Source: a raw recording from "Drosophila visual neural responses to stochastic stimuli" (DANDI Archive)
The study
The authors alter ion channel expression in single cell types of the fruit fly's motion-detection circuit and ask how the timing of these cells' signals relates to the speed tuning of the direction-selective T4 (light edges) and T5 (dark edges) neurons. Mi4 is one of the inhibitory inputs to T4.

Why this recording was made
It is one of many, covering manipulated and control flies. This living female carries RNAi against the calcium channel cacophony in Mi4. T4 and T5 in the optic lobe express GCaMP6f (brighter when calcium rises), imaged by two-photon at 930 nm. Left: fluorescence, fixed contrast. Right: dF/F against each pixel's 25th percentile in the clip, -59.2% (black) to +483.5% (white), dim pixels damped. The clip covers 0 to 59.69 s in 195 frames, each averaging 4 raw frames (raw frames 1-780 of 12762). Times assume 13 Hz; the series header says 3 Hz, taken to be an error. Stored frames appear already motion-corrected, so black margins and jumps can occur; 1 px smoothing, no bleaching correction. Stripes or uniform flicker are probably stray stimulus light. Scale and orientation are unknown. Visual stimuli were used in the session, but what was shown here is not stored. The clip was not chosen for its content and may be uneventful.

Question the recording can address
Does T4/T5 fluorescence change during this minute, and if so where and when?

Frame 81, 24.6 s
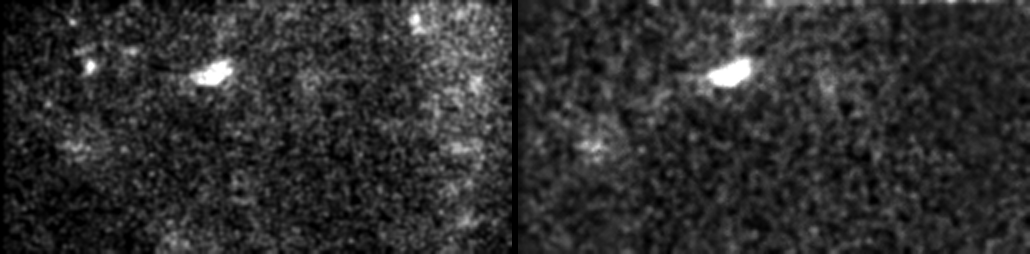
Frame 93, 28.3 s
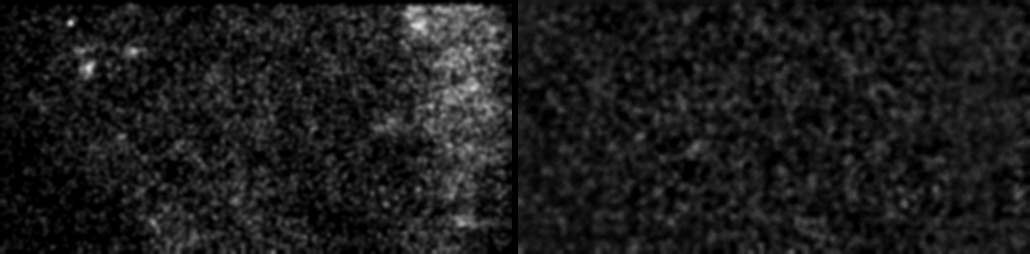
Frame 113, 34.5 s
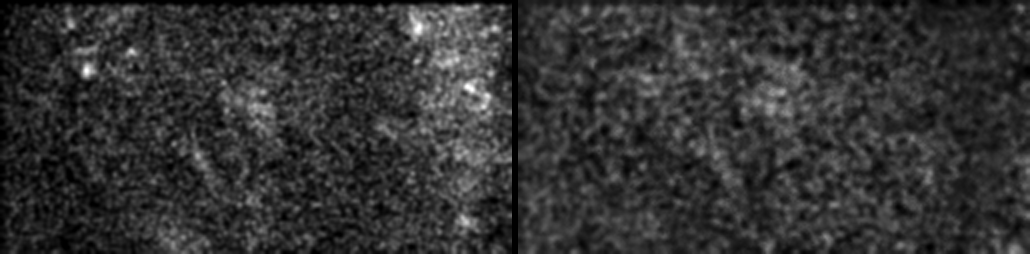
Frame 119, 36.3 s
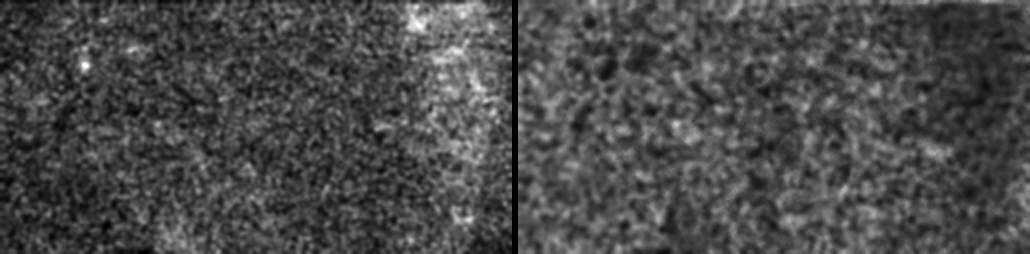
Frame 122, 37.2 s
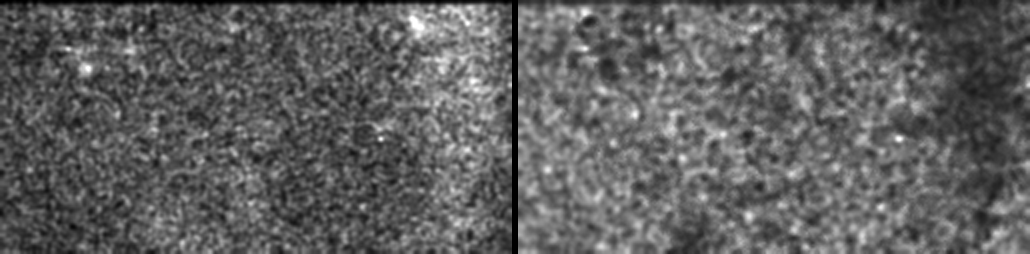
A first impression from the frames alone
Side fronts accompany the central wave only while light falls. Frames: a second patch on the compact-spot side is visible at 24.6 and 25.5 s moving inward, and at 45.8 and 46.8 s moving outward. There is no clear counterpart during rising light at 12-14 or 33-35 s. Established: T5 dendrites lie in the lobula and their axons go to the lobula plate, so one dark edge should activate two separate maps at once, while T4 has its dendrites in the medulla. Inference: the side front might be T5 dendrites in the lobula and the central front T4/T5 terminals in the lobula plate. That would give an internal T5 label, useful because T5 lacks direct Mi4 input. The brighter background in the later part of rising sweeps could hide a weak side response.

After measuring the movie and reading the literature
Dark-edge-only side signal, probably T5 dendrites
In this fly, a second patch of neural activity beside the main response sweeps along its own path in both darkening sweeps and in neither brightening sweep, as expected if the microscope also sees the input branches of the dark-edge detecting cells.

T4 and T5 neurons report moving light and dark edges. T4 gathers input in the medulla, T5 in the first layer of the lobula, and both send terminals to the lobula plate. A plane crossing lobula and lobula plate should show a dark edge twice but a light edge once, apart from any medulla it catches.

The tests that would settle this reading, anatomy and cell-type-specific drivers, cannot be run here. What follows names neuropils by inference.

Stray light shows two rises and two falls. Each brings a central wave, down for the first pair and up for the second. A second front on the compact-spot side accompanies 2 of 2 falls and 0 of 2 rises. It runs along one track in frames 79-87 and retraces it in frames 148-156. Its score is 36 and 41 in the falls and at most 5.3 in the rises; a half-size copy added to the rises scores 13-17, though a quarter-size one could be missed in one rise. Choosing the track without reference to these events gives the same answer: 45 and 51 in the falls, 15 and 15 in the rises, 15 and 18 in empty bright periods.

T5 dendrites fit. The left front has about the same strength for both directions, while the central wave shifts from x 105-117 to x 123-135 with direction for both polarities, like neighbouring tuned layers. A thin line between them prefers light in one rise, consistent with T4 fibres in the chiasm, but is weak in the other.

Some measurements limit the claim. Band-side patches are also dark-selective and cannot be the same lobula layer, so the idea explains at most one of the two side fronts. An upper-left patch prefers light, so side signals in general are not exclusive to falling light.

In other flies, 2 of 5 (both Mi4 knock-down) show a reversing dark-only side track. One control has a dark-preferring patch without clear travel, and two flies show no track, one of them uninformative. The control is mildly against a knock-down effect but cannot exclude one.

The biology is established. T5 prefers dark edges (PMC7069908), its dendrites occupy lobula layer 1 (PMC6338461), and placing regions on lobula or medulla to isolate T5 or T4 dendrites is published (PMC5737883). The source paper could not be opened. The observation is sound and could help annotate these recordings, but it is an expected case.

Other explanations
1. T5-dominated terminals in another lobula-plate layer, with T4 weak there (orthogonal tuning, or Mi4 knock-down): about 15% for the left front, about 50% for the band-side patches. For: the band-side patches lie close and parallel to the centre. Against, for the left: separate oblique track, no clear direction preference, ON-preferring line in between.
2. Band-side patches are T5 cell-body fibres or cell bodies: about 25% for that side; untested.
3. An equal-size ON response hidden by background: below 3% (injection; unbiased line search). A quarter-size response is not excluded in ON2.
4. Processing or motion artefact: below 2%. Averaging four raw frames (0.31 s) can blur a front and hide very brief events but cannot make a local spot retrace its path or choose a polarity. The measurement used the fixed-contrast fluorescence panel, not the projected dF/F baseline; stray light and per-pixel shading were subtracted. Stored motion correction shifts whole frames, whereas stationary bright spots do not move with the front. The excerpt limits the number of sweeps and cannot create the front.
5. Mi4 knock-down removes an ON side response: about 5%; one control with an OFF-preferring patch does not settle it.

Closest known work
Nearest: PMC5737883 (opened): GCaMP6m in layer-3 T4/T5 cells; regions placed on medulla or lobula isolate T4 or T5 dendrites in vivo. Same: location gives a T5 label. Differs: hand-placed regions, reverse-phi stimuli, one subtype. Left as new: only that such a label appears unprompted beside the terminals in these archive clips.
PMC8371135 (opened): GCaMP6f in T5 recorded in the lobula on T5 dendrites. Differs: T5-targeted; no simultaneous terminals in the passages read.
PMC7069908 (opened): reviews Maisak et al. 2013, T4 ON and T5 OFF edges by driver line.
PMC6797552 (opened): anatomy of T4 and T5 fibres, cell bodies in lobula-plate cortex, T5 dendrites in Lo1; no activity.
PMC6338461 (opened): connectome; T5 dendrites confined to Lo1.
PMC5582866 (opened): direction map of lobula-plate layers.
PMC13211874 (opened): separates T4 and T5 pixels by contrast preference in lobula-plate layers.

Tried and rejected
Hidden-by-brightness explanation: rejected for half-size or larger fronts. Circular choice of track: tested with random lines and with pixels picked on one sweep and tested on the other; the result held. A side track in every fly: rejected; not found in rec_15982803 or rec_15982548. Travel of the control's patch: its centre moves (43,75) to (53,56) in frames 75-78 and stays between x 42-53 in frames 152-159 with no orderly reversal, so travel is not claimed. Both flanking fronts as one lobula layer: rejected on geometry. Band as a T4 dendrite map: no coherent travelling front. Searches for this exact dual-front picture: none found.

